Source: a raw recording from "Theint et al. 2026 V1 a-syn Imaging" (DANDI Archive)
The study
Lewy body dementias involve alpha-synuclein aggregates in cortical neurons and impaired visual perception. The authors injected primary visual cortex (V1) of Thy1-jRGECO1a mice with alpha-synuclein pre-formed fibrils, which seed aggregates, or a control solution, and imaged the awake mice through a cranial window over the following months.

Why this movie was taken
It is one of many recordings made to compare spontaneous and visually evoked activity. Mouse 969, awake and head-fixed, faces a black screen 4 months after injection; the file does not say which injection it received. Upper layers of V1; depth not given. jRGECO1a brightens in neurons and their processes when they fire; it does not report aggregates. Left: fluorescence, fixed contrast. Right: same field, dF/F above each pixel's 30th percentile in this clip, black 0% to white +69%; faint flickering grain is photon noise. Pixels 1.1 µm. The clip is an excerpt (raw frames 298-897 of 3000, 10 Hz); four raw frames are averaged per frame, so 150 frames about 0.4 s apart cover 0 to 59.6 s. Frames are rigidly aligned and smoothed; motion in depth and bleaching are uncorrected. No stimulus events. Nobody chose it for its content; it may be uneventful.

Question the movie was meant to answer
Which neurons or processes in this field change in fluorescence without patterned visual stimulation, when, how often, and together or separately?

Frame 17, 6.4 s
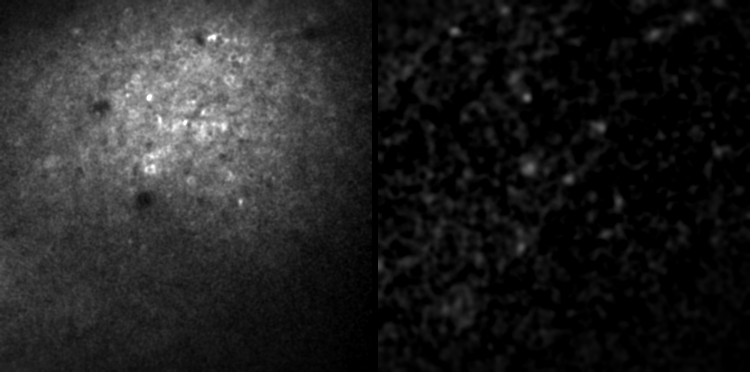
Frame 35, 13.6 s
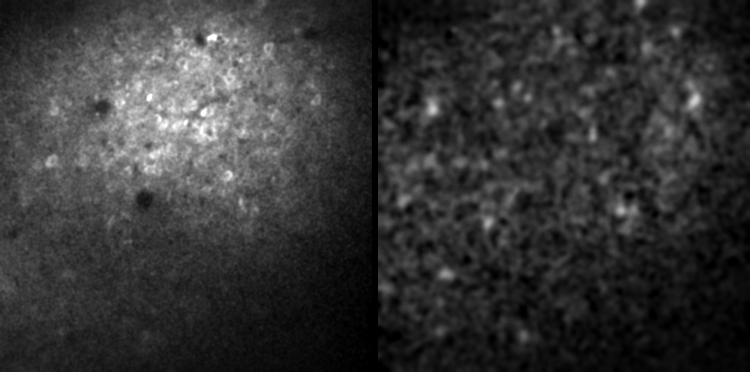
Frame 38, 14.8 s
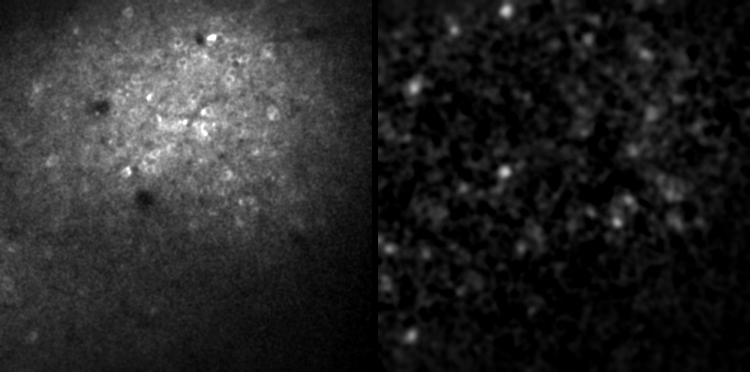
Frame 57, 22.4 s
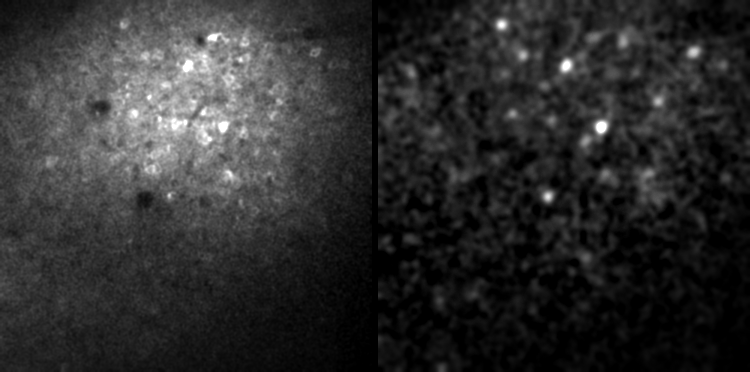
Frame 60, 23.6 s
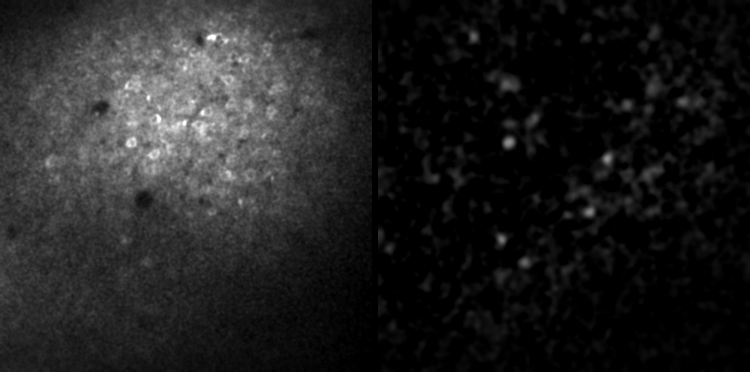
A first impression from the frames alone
A compact spot rises with a distant soma, but can outlast it. The spot and the far-right soma rise together at 2.8, 30.0 and 31.2 s. The spot is still raised at 4.8 s, when the soma is near baseline, and stays strong at 30.4 s, after the soma's broad patch has faded. The soma also fires at 45.6 and 59.6 s without a clear spot signal, so the coupling is conditional. Inference: the spot could be a small separate cell under shared drive, or a dendrite in cross-section with a longer calcium signal. A dendrite of the far-right cell is possible but unproven.

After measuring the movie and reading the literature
Two distant cortical neurons briefly share firing bursts
A small bright spot that looks like a neuron's cell body brightened together with another neuron about 0.1 mm away in two strong bursts, and what looked like a longer-lasting signal was mostly the spot brightening again while its display was clipped.

What could not be tested comes first. There is no depth stack, raw 10 Hz data or full recording here, so the identity of the spot, the order of onset and the persistence of the pairing remain open. One test also came out against the pairing: on the spot's unclipped rim, only 2 of 7 soma episodes overlap a spot episode, no more than chance (p = 0.20).

In a mouse facing a black screen, a small spot beside a thin dark line brightens with a neuron about 116 µm away at 2.8, 30.0 and 31.2 s, as the reader said. These are two strong bursts. Over the minute r is 0.73, third of 4,604 distant pairs, with a field-wide p of 0.008-0.03. It survives removal of local background and of the population mean. Without the two bursts r is about 0.26, so the claim is narrow: two shared bursts in one pair.

The suggestion of a longer calcium signal is not established. The spot is bright at 4.8 and 30.4 s while the soma is low, but it falls and then climbs again, in core and rim alike. It also brightens alone at 6.8-7.2 and 10.4 s, which the reader missed. The display contributes: up to 69% of core pixels sit at the left-panel ceiling, which flattens peaks. On unclipped rim pixels the 0.4 s decay is mid-field (52nd percentile of 83), although the 0.8 s value is at the 86th, so a slightly slower tail remains possible. At 45.6 and 59.6 s the spot is weak, not absent. Part of the patch at 30.0 s is a neighbouring cell.

The spot's crescent outline and size of about 10 µm, with independent events, favour a separate neuron, at about 75%. That is inference, as are shared drive and renewed firing.

Could processing have made this? Rigid alignment, averaging and smoothing cannot create paired signals 116 µm apart, and no shared motion was found. Averaging four raw frames does hide onset order and fast decay, the fixed contrast clips the spot, and choosing one minute leaves few events.

The field was not found in two other mouse 969 movies. Distant pairs above chance are common: 4 of 5 other movies, the gratings movie being the exception. The nearest paper opened, PMC8376248, describes such spontaneous groups in awake mouse visual cortex; only this single example is left. The source paper could not be opened, and no link to alpha-synuclein can be drawn.

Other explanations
1. Process of the far-right cell: about 5%. For: r 0.73. Against: independent events both ways, soma-like outline, no linking process in the seeded map; a link out of plane cannot be seen.
2. Process of a third neuron, cut across: about 15%. For: depth unknown; it is slightly smaller than the median cell. Against: crescent about 10 µm across.
3. Truly longer calcium signal in the spot: about 15%, may coexist with the main explanation. For: core 0.62, rim 0.8 s ratio at the 86th percentile. Against: rim 0.4 s ratio at the 52nd percentile, right panel at the 63rd, renewed rises.
4. Coincidence chosen after the fact: about 15%, may coexist. For: two bursts, rim episode test p = 0.20. Against: field-wide p 0.008-0.03, single-pair shift p about 0.008 with either burst removed. Circular shifts do not model changes in behavioural state.
5. Motion, depth or background artefact: under 3%. Against: shift at most 0.4 px, no matching whole-field change, r kept after background and population-mean removal.

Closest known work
Nearest: PMC8376248 (opened, passages read): spontaneous coactive ensembles in layer 2/3 visual cortex of awake mice, tested against circular shifts. Same: phenomenon, area, type of null. Differs: GCaMP6, weeks of imaging, groups of cells. Nothing is left as new beyond this one pair as an example.
PMC8643497 (opened): after striatal fibril seeding, pairwise correlations in somatosensory cortex rise during whisking, not at rest. Same: fibril model, correlations. Differs: area and group comparison; this mouse's injection is unknown.
PMC6181368 (opened): Thy1-jRGECO1a, V1 half-decay 110-180 ms. Differs: anaesthetised, gratings.
PMC4846379 (opened): viral jRGECO1a, V1 half-decay 390 ms; lysosomal puncta have high baseline and lower dF/F, unlike this spot.
PMC6974354 (not opened; abstract): soma-dendrite coupling in V1 layer 5; bears on the process rivals.

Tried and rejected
- Slower decay in the spot: weakened, not excluded. Clipping found; same-rule rim and right-panel comparison is near the field middle at 0.4 s but at the 86th percentile at 0.8 s.
- Dendritic link: none in the seeded map.
- Motion, repeated frames, whole-field brightening: none matched.
- Background or population signal: r 0.76 raw, 0.71-0.73 subtracted, 0.73 with population mean removed.
- Episode overlap on unclipped pixels: not above chance.
- Same pair in other movies of mouse 969: field not found.
- Onset order: best lag 0, unresolved at 0.4 s.

